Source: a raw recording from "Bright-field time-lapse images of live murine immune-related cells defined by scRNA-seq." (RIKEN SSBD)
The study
The depositors filmed single live mouse cells in bright field, then isolated each with an automated cell picker and assigned its type by single-cell RNA sequencing. One set covers three cell lines (T cell, leukemia, hematopoietic progenitor), apparently imaged as a mixture (inferred from the file name); the other covers primary blood CD4+ T, CD8+ T and B cells.

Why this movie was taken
It is one of many single-cell recordings pairing label-free images with a sequencing-defined type; it was not chosen for a particular event. This cell was assigned to the hematopoietic progenitor line. Greyscale transmitted light, 20x objective, one focal plane; brightness is optical contrast and depends on focus, not a reporter. 30 frames, 1 min apart, 0 to 29 min. The field is a 32 x 32 µm crop, enlarged 4x by interpolation (0.08 µm per pixel as shown; 0.32 µm originally), with fixed contrast and no frames dropped or averaged. The crop appears re-centred on the cell in each frame (inferred), so travel cannot be measured. No treatment is recorded; medium, temperature and substrate are unknown.

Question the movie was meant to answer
What do the outline, size and internal bright-field texture of this cell look like over 29 min, and do they change?

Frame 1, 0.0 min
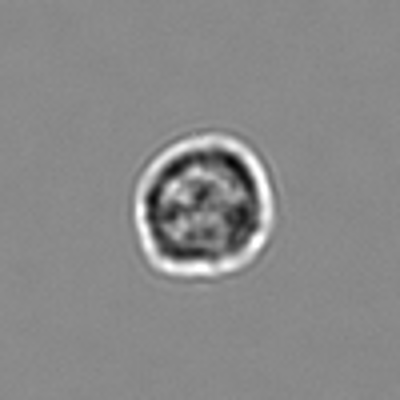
This is a single mouse hematopoietic progenitor cell, a type that normally grows in suspension: a thin shell of cytoplasm around a large nucleus, enclosed by a membrane that an actomyosin cortex holds under tension. In such cells, cortical tension and internal pressure favour a round shape, while local actin assembly or myosin contraction can push out or pull in the edge within seconds to minutes. Nothing is labelled, so contrast comes from refractive index and focus. The recording asks how far outline, size and internal texture stay constant over half an hour in an apparently untreated cell whose identity was read from its RNA.

At the start the cell is rounded, about 11–12 µm across including its bright optical rim and about 9 µm inside it, and not polarised: it has no leading edge, trailing uropod or bleb. Its outline is slightly angular, flatter along one side, which suggests uneven cortical tension. The flattening is seen side-on to the dish floor, so it says nothing about contact with the substrate underneath. The continuous, sharp rim fits an intact membrane, and there is no sign of the shrinkage or fragmentation of apoptosis. Inside, coarse light and dark patches probably combine chromatin, nucleoli and organelles such as mitochondria, but a nuclear boundary cannot be assigned with confidence. The cell shows no cleavage furrow, and its cycle stage cannot be read from this frame.

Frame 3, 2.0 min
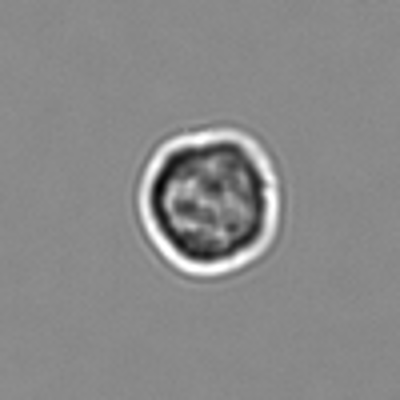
The progenitor is remodelling its outline from minute to minute without a clear change in size. It becomes slightly wider than tall at 1 min, then slightly taller than wide at 2 min, with both axes staying near 11–12 µm. By 2 min the original flat side has rounded out, while a shallow dent and a small notch have appeared elsewhere on the edge. Actomyosin probably tightens and relaxes in local patches of cortex, shifting cytoplasm at nearly constant volume. A loosely held cell rolling could also turn its long axis and move the flat side.

The coarse interior patches also rearrange between frames, too much to follow individual ones. Organelle movement, cell rotation or a small focus shift could each contribute; the more even dark band inside the rim may be partly focus. The cell has set up no lasting front or rear.

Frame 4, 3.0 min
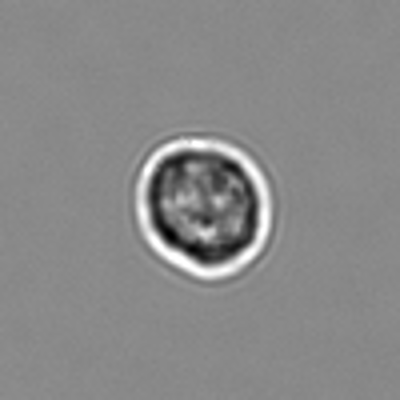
The progenitor keeps reshaping its cortex locally: within one minute it has smoothed out the shallow dent and the small edge notch seen at 2 min, while a different stretch of edge has flattened and turned slightly inward. Next to that stretch the outline now bulges into a blunt corner. This fits a cortex whose actomyosin tension rises and relaxes in short-lived patches, with cytoplasm pushed toward neighbouring, softer regions. Rolling could instead carry an existing dent to a new position, and one frame per minute cannot separate the two.

The cell stays about 11 µm across; its slightly smaller outline is within what focus or a change in orientation could produce, so it is not evidence of volume loss. The corner has a smooth, continuous rim and no clear, organelle-poor cap, so it does not look like a bleb or a pseudopod. Interior patches have rearranged again, without a traceable structure that would reveal rotation.

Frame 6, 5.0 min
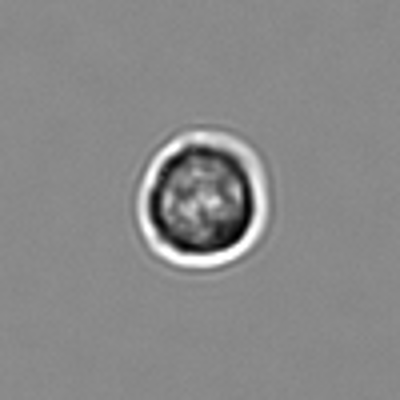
The progenitor turns over its cortical irregularities within a minute or so: the blunt corner of 3 min is replaced at 4 min by a many-sided outline with several shallow corners and a flattened base, and by 5 min most of these have relaxed into a smoother, rounder contour. Local actomyosin tension probably rises and falls in different patches, while tension across the whole cortex pulls the cell back toward round. The lack of a persisting corner argues against a stable protrusion, though rolling could still contribute.

At 5 min one shoulder of the cell has a broader, fainter rim, which could be a thin, organelle-poor bulge of membrane or simply a tilted edge out of focus; a single frame cannot decide. A thick dark crescent lies on a different flank, about a quarter turn away, where a smaller dark patch was already present at 4 min. Because the two are not opposite each other, they do not suggest a cell body displaced away from a bulge; the crescent may be a locally thicker or denser zone of cytoplasm. The slightly smaller outline, about 10–11 µm, is within the focus uncertainty and does not show volume loss.

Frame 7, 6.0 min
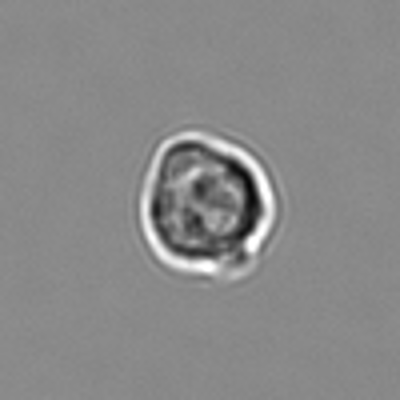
The progenitor now pushes out its first distinct protrusion, a knob about 3 µm wide that stands about 1 µm beyond the cell body. Its rim is faint, and the body's bright edge breaks off sharply on either side, so it is probably thin and poor in organelles, though a small dark spot lies near its base. A bleb, where pressure inflates membrane over weakened cortex, fits its small size and appearance within a minute; a short actin-driven pseudopod is also possible, and one frame cannot separate them. Debris touching the cell is less likely but not excluded.

At the opposite end, the cell body forms a broad, blunt lobe beside a newly flattened side, so the cell is briefly elongated to about 12 µm. A pale streak crosses the base of this lobe and could be a nuclear edge or fold, but that is a guess. The knob emerges where the dark crescent lay at 5 min, not at the faint shoulder, which has now flattened; that weakens the earlier suggestion of a bulge there, unless the cell rolled.

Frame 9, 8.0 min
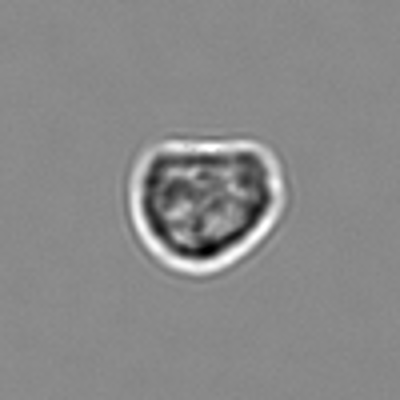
The progenitor takes back its knob within a minute, and by 7 min the edge there is continuous again, beside a thick dark band. That flank was already dark at 5 min, before the knob, so the band is not simply a product of the retraction. In other cells, a bleb stops growing after about 10–30 s and its rebuilt actin cortex draws it back over 1–2 min (PMC4632591), so the quick loss is compatible with a small bleb. It does not single one out: a brief pseudopod, detached debris or rotation out of view remains possible.

After rounding up to a faintly many-sided outline, the cell deforms more strongly than before: by 8 min one side is flat to slightly concave over about 7 µm, between two blunt shoulders, while the opposite side tapers to a rounded point. It has widened to about 12 µm as it shortened to about 11 µm, which fits cytoplasm being displaced without obvious volume loss. A broad patch of contracting cortex is probable, though a turned cell could show a similar profile. The indentation is one-sided and shallow, so it is not a cleavage furrow, and one frame does not establish polarity.

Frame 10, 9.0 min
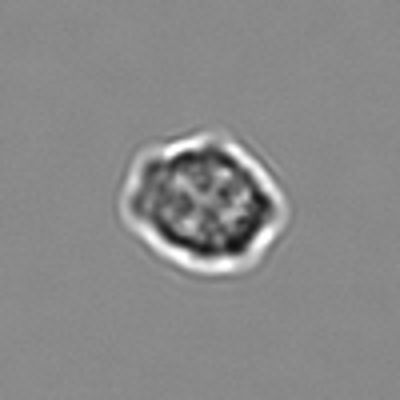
The progenitor releases its broad flattening within a minute and bulges at both ends of a new long axis, so the 8 min shape was not a lasting polarity. The formerly concave side now rises to a blunt corner between two straight edges, as expected if contracted cortex there relaxed, although a turn of the cell could also replace that profile.

On a neighbouring flank a new lobe stands out by about 1 µm. It is wider than the 6 min knob, about 5 µm across, and its faint rim and the body's abruptly ending bright edge suggest a thinner region, probably a bleb or a short, broad pseudopod. It holds grey, mottled material rather than a clear cap, so some cytoplasm has probably already entered it. The opposite end rises about as far but as a narrower, pointed corner, so neither end is a clear front. The rim also fades at smaller corners around the cell, possibly where membrane bulges between stiffer stretches of cortex.

The cell is about 13 µm long including its rim, but this flat view cannot separate spreading from volume gain. No furrow is visible.

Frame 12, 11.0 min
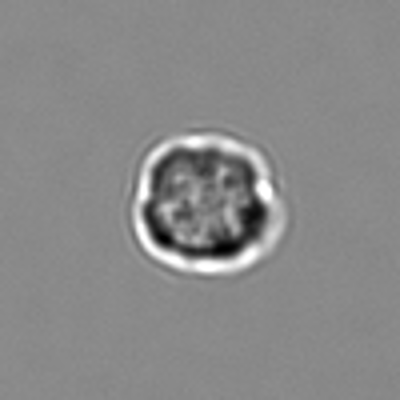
The progenitor loses one bulge quickly while holding on to another. By 10 min it has taken back the 9 min lobe, even though that lobe already held cytoplasm, and the body there is round again. Cortex reassembling under the membrane and contracting would explain this, as for the earlier knob. A faint-rimmed cap on a neighbouring edge at 10 min is also gone by 11 min.

On the side opposite the old lobe, the bulge lasts longer. The corner seen at 9 min becomes a narrow, tapered point at 10 min and a low, broad bulge with a faint rim at 11 min, always facing nearly the same way, while its height falls from about 0.9 to 0.5 µm. Because it does not grow as the lobe retracts, it is probably not being filled by cytoplasm displaced from there; a stretch of weak cortex that yields for at least two minutes fits better, although rolling could still bring different edges into view.

At 11 min shallow notches roughly face each other across the cell, one at the border of this bulge. Uneven cortical tension is the likelier cause; an early cleavage furrow cannot be excluded, but the cell has not elongated and no chromosomes are identifiable. It measures about 12 by 11 µm including its rim, so the 13 µm length at 9 min was transient.

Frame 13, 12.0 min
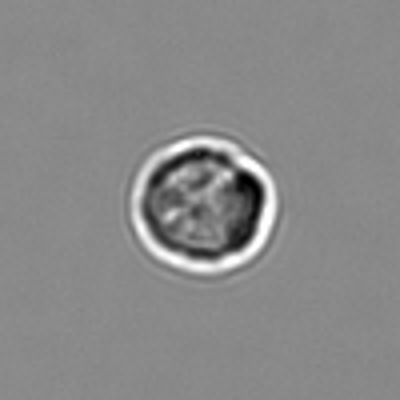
The progenitor rounds up again within a minute. The notch on the far side at 11 min is gone, while one beside the former bulge remains, displaced somewhat along the edge. A cleavage furrow would be expected to persist and deepen on both sides, so this favours brief, uneven cortical tension, although a turn of the cell could hide a notch.

The low bulge has also lost its faint rim: the edge there is now bright and continuous, next to a thick dark crescent and a fairly smooth, even-textured zone. Either the bulge was drawn back, or cytoplasm filled it as cortex re-formed beneath its membrane. A dark band also lay behind the knob site at 7 min, but that flank was dark before the knob appeared, and this one was dark before the bulge closed. Such bands therefore need not mark newly remodelled cytoplasm; a denser or thicker part of the cell, tilt or focus could each produce them.

The remaining notch, at the end of the crescent, may be a stiffer stretch of cortex bordering the former bulge. The cell measures about 11.5 by 11 µm including its rim, with no clear volume change.

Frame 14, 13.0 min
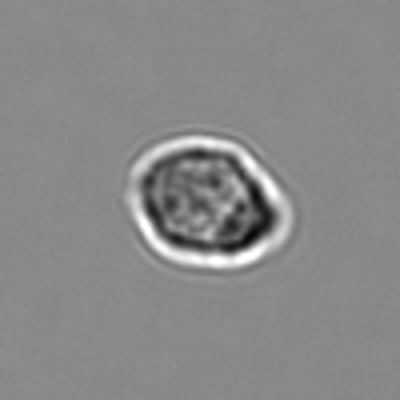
The progenitor loses the round shape of 12 min and stretches to about 13 by 10.5 µm, pushing out a blunt tip from the flank that held the dark crescent. The tip has a faint-rimmed cap about 4–5 µm wide, and the body's bright rim ends abruptly on either side of it, as at the earlier lobes, so another bleb or short pseudopod is probable. The edge that carried the small notch is now pulled straight over about 5 µm. Contraction there could have driven cytoplasm toward the tip, although rolling could also present a longer profile.

A low bulge stood on roughly this flank at 11 min, so the cortex there may still be weak after its recent remodelling. Dark spots now lie just behind the tip, perhaps organelles entering the smoother zone, but they cannot be traced from 12 min. The opposite end also has a small faint-rimmed corner, so both ends bulge and no clear front or rear is established. The narrower width makes true swelling unnecessary, and no furrow is visible.

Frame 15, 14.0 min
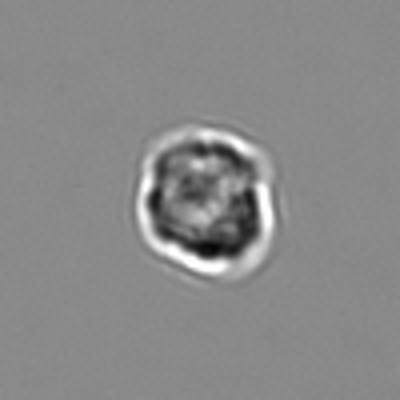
The progenitor takes back its blunt tip within a minute and shortens from about 13 to 11 µm along that axis, while lengthening to about 12 µm across it. The flank that bulged is now nearly straight with a bright, continuous rim, as expected if cortex re-formed there and contracted. This exchange between axes fits displaced cytoplasm better than volume change, although a turn of the cell would look similar.

Next to the former tip, a rounded corner now has a broad, faint-rimmed cap. It may be a new bleb fed by the retraction, or the same bulge shifted sideways. A smaller corner and a broad shoulder on the far side also have faint rims, so the cortex probably yields at several sites at once, with no single front.

The dark spots behind the tip can no longer be followed. The interior looks more blended, perhaps from tilt or focus, and a faint curved boundary near the new cap could be a nuclear edge, but that is a guess.

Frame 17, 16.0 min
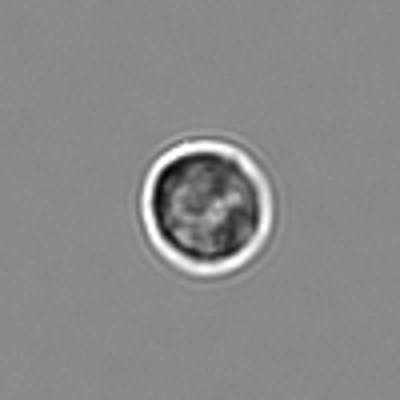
The progenitor draws in all its bulges and rounds up, so its cortex now seems to be under more even tension. The faint-rimmed caps of 14 min are gone by 15 min, and by 16 min a continuous bright rim encloses a nearly circular cell, about 10.5 by 11 µm, with one slight flattening. The interior layout at 14 min, with a dark granular zone on one flank and a paler path to a corner, is still recognisable at 15 min, so the caps were probably drawn in rather than rolled out of view. Actomyosin has probably re-formed beneath the bare membrane and contracted, or the drive to bleb has paused. The smaller outline need not mean volume loss, because a cell that rounds up can become taller; a focus shift may also add to the even rim.

This activity was not spread evenly around the cell. From 5 to 15 min the same flank stayed on its darker side, and the knob of 6 min, the bulge of 9–11 min, the tip of 13 min and one cap of 14 min all rose there or close by. The cell therefore probably kept its orientation and had a weak or more contractile sector for about ten minutes, though other sites bulged too and a tilt of the cell could also darken one side. By 16 min this bias is lost.

At 15 min a pale streak reaches the edge where a small corner had bulged, and by 16 min a pale curved band could follow a nuclear fold, but both readings are guesses. No condensed chromosomes can be identified, so this rounding is not evidence of mitosis.

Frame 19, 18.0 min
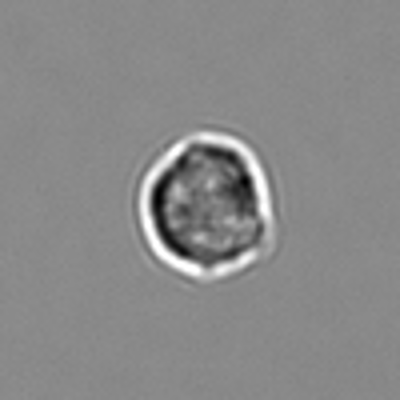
The progenitor holds its round shape for about another minute, then resumes blebbing-like activity, so its cortex had probably paused rather than settled into lasting, even tension. At 17 min it is nearly circular, about 11 µm across with a continuous bright rim, and the slight flattening of 16 min is gone. By 18 min it is about 12 by 11 µm and angular, with two long flanks pulled nearly straight.

One corner now has a faint-rimmed cap about 3 µm wide, standing out by less than 1 µm, and a smaller pointed corner nearby also interrupts the bright rim. Contraction along the straight flanks could raise pressure and push membrane out where cortex is weak; small pseudopods or a turned cell remain possible. Pale, mottled cytoplasm reaches the larger cap's base, but a thin dark line separates them, perhaps remaining cortex.

The compact bright spot near the cell centre at 17 min is gone by 18 min, and may be only a focus effect of the rounded cell. The quick loss of rounding further weakens a mitotic reading.

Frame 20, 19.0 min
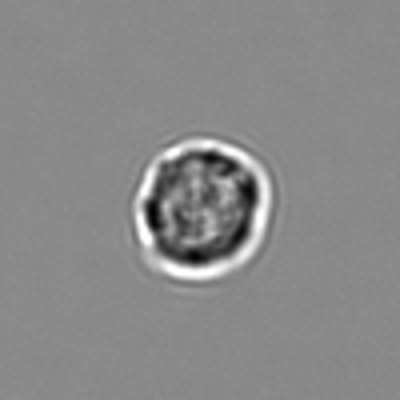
The progenitor draws in both of its bulges within a minute and rounds up again, while its cortex already yields at a new site. Where the cap and the pointed corner stood at 18 min, a bright, continuous rim now closes over a dark band, as after earlier retractions. The two straight flanks have also relaxed into curves, and the cell shortens from about 12 to 11.5 µm at a width near 11 µm. Actomyosin probably re-formed under the bare membrane and contracted, with no clear sign of volume change.

Past the former pointed corner, a faint-rimmed cap about 2 µm wide interrupts the rim and barely stands out. It is probably a small or early bleb, although a turn of the cell could have carried an older bulge there.

The interior is sharper and more granular, with pale curved strands surrounded by separate dark patches beneath the rim. These could outline a lobed nucleus or clustered organelles, but a focus change may have revealed them.

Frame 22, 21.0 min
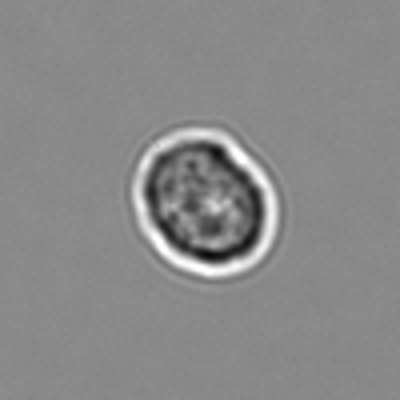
The progenitor runs another bulge through its cycle, this time growing and retracting within two minutes. By 20 min the small cap of 19 min has closed under a continuous bright rim, so it did not expand. Nearly opposite, the cell pushes out a blunt corner beside a straightened flank. Pale, mottled cytoplasm already fills this corner and the rim over it is only slightly thinned, so it is either a bleb in which cortex is re-forming or a short pseudopod.

By 21 min the corner is gone, and that side is flattened and slightly indented over a dark band. Cortex probably re-formed there and contracted past round, squeezing the cell into an oval of about 12.5 by 10.5 µm; a turn of the cell could also contribute. The continuous rim shows no faint caps, and the one-sided dent is not a furrow. A dark patch inside might be a nucleolus, but that is a guess.

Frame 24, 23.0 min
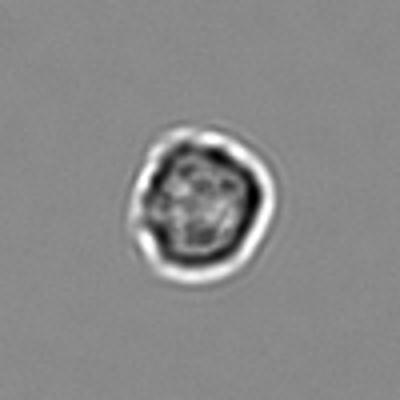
The progenitor releases the indentation of 21 min within a minute and yields at new sites on the opposite side. At 22 min it is many-sided, with two straight flanks meeting at a blunt point and a broader, fainter rim over a neighbouring corner. Tension along those flanks probably pushes cytoplasm toward softer cortex.

By 23 min the flanks have largely rounded out, but close to that corner the bright rim is interrupted over about 2–3 µm. Mottled cytoplasm reaches this gap, and the membrane barely stands out, so it is probably a low bleb already filling, perhaps the same weak spot displaced along the edge. A second, fainter-rimmed corner suggests another yielding patch.

A dark spot ringed by a pale band near the 22 min corner cannot be followed to 23 min. The larger dark patch of 21 min, however, stays in nearly the same place: it is faint at 22 min and clear again at 23 min. The interior probably did not turn much over these two minutes, so the changes of outline are better explained by the cell deforming than by rolling. The patch could be a nucleolus or a cluster of organelles; its identity remains uncertain. The cell measures about 12.5 by 11.5 µm, without clear volume change.

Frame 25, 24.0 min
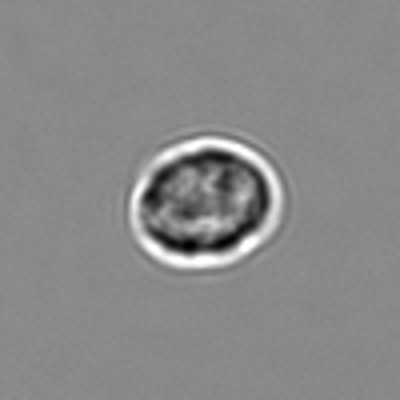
The progenitor closes its low bleb within a minute and squeezes into a smooth oval, about 12 by 10.5 µm, much like its shape at 21 min but with the long axis pointing another way. Both interrupted stretches of rim from 23 min are now bright and continuous, so cortex has probably re-formed there and taken up tension again. At the former gap, mottled cytoplasm still reaches the edge with almost no dark band between, which fits a bulge that filled as its cortex rebuilt, rather than one emptied back into the body.

The cell shortens by nearly 2 µm along one axis but widens by only about 0.5 µm. Its smaller outline need not mean volume loss, because it may have become taller, turned or shifted in focus. Two opposite flanks are slightly flattened, perhaps by contracting cortex, but there is no paired furrow.

The dark patch that held its place from 21 to 23 min cannot be matched to those now visible. Either the cell has turned or changed focus as it became oval, or the patch was a movable cluster of organelles; its loss does not decide whether it was a nucleolus.

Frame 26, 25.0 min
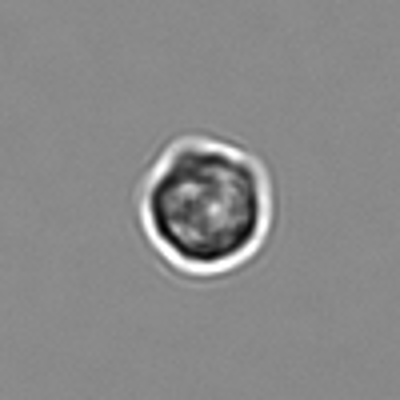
The progenitor gives up its oval within a minute, drawing in the long axis from about 12 to 10.5 µm while the other axis grows only slightly, to about 11 µm. At the same time its cortex yields again: a blunt corner about 3 µm wide now rises between two straightened flanks, one slightly concave. Contraction along those flanks probably pushes cytoplasm into the corner. Its rim is fainter but unbroken, and dark, mottled material already fills it, so a low bleb that is filling, or a short pseudopod, fits better than a bare membrane bulge. A neighbouring shoulder also has a broader, fainter rim and may be a second soft patch. The rest of the edge is smooth and bright.

The smaller outline could mean a taller or turned cell, so it does not show volume loss. A compact bright spot lies near the centre, as at 17 min when the cell was also compact, which favours a focusing effect of the rounded body over a fixed organelle.

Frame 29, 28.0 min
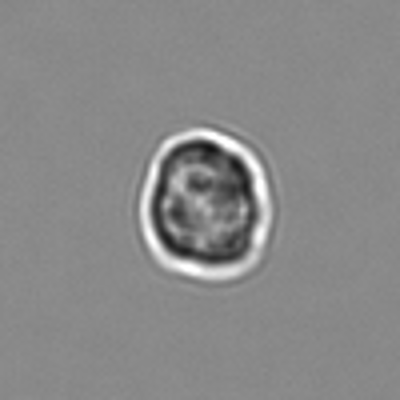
The progenitor draws in its blunt corner within a minute, stays rounded for about two minutes, then deforms at new sites. At 26 and 27 min a bright, continuous rim encloses a cell about 10.5 by 11.5 µm, with only a flattened flank and then a low corner, as expected if cortex re-formed and tension evened out.

By 28 min it lengthens to about 12 µm at nearly unchanged width. One end swells into a broad lobe about 5 µm wide, bordered by shallow dents. Its slightly fainter but unbroken rim and mottled contents suggest soft cortex already backed by cytoplasm; a turned cell could look similar. The dents on the two long sides are shallow and offset, so uneven cortical tension is likelier than a cleavage furrow, though one frame cannot settle it.

A dark spot under a pale arc could be a nucleolus, but it cannot be traced back. The central bright spot is absent at 26 and 27 min despite the compact shape, which weakens my earlier focusing explanation.

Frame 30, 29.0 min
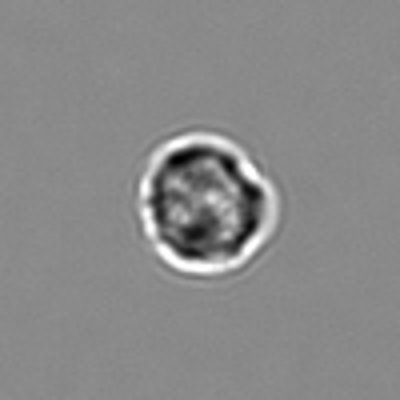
The progenitor draws in its broad end lobe within a minute, shortening from about 12 to 11 µm and widening to about 11 µm, while its cortex yields on a neighbouring flank. The new bulge is about 4–5 µm wide and stands out by less than 1 µm. Its rim is fainter, and a sharp notch marks one end, as expected if membrane bulges beside stiffer cortex. It is probably a low bleb, perhaps fed by the retracting lobe, though a sideways shift of that lobe or a turn of the cell is possible. The offset dents of 28 min are gone, further weakening a furrow. The opposite rim is beaded, possibly with smaller soft patches.

The dark spot under the pale arc is lost, so its identity as a nucleolus remains unsupported.

Over 29 min the cell has stayed near 10.5–13 µm including its rim, with repeated, mostly short-lived bulges, and shows no division or apoptotic fragmentation. One flank was favoured for about ten minutes, from 5 to 15 min, but the bias was lost and no front or rear became established. Its interior layout can sometimes be matched for a minute or two, as at 14–15 and 21–23 min, but no organelle can be traced for longer.

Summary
This hematopoietic progenitor behaves as a round cell whose cortex is constantly remodelled. Actomyosin tension probably varies from patch to patch, so contraction in one place pushes cytoplasm out where the cortex is weak, and rebuilt cortex then pulls the bulge back. The cell began rounded (0 min) and changed outline almost every minute, mildly until 5 min and more strongly afterwards. A thin knob appeared at 6 min and was gone by 7 min. A broad flattening at 8 min gave way to a 5 µm lobe and an opposite corner at 9 min; the lobe was gone at 10 min, but the corner persisted as a bulge to 11 min. A blunt tip at 13 min was replaced by faint-rimmed caps at 14 min. The cell rounded up at 16–17 min, bulged again from 18 min, became a smooth oval at 21 and 24 min, was compact at 26–27 min, and ended with a low, notched bulge (29 min). Blebs fit best, but short pseudopods were not excluded; rolling is less likely where the interior kept its layout (14–15, 21–23 min). No division, established front or rear, or apoptotic fragmentation appeared.

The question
The movie answers this partly. For outline the answer is clear: the cell alternates between nearly round (16–17 min), flattened (8 min), angular with caps (14 min) and oval (21 min), and returns close to round without a lasting trend. Its size, including the optical rim, stays near 10.5–13 µm, and its mean projected area shows no trend; smaller outlines coincide with brighter rims, as expected from changes in focus or height. Constant volume is likely but unproven. Interior texture stays coarse and patchy and usually rearranges beyond recognition within a minute or two; focus, rotation and organelle movement cannot be fully separated, and neither a nuclear boundary nor any organelle is identifiable. Two other progenitor cells and a T-line cell from the same set also change outline from minute to minute, so such bulging is not by itself a mark of this cell type.

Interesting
1. The cell repeatedly forms bulges, most of which disappear within about a minute (6–7, 9–10, 13–14 min), compatible with the 1–2 min retraction described for blebs (PMC4632591). This could be spontaneous blebbing, or a response to handling or weak adhesion shared by the other cells. I am fairly confident of the shape changes, moderately of blebbing. Film membrane and F-actin markers every 1–2 s; blebs should start without actin, and blebbistatin should reduce them.

2. From 5 to 15 min one flank stayed on the darker side of the cell, and several bulges rose there or close by (6, 9–11, 13, 14 min); dark crescents preceded bulges (5, 12 min) as well as following them (7 min). The cell may have kept a weak or more contractile sector for about ten minutes, perhaps beside an off-centre nucleus. Confidence is moderate for the bias, low for its cause, because tilt can darken one side. Nuclear, myosin and membrane labels in 3D would test it.

3. Shape activity pauses at 16–17 and 26–27 min, then resumes. Whole-cortex tension or RhoA activity may fluctuate, but with two pauses this could be chance, and bulges facing up or down would be missed. Confidence is low. Longer 3D recordings with a RhoA or myosin reporter would test it.

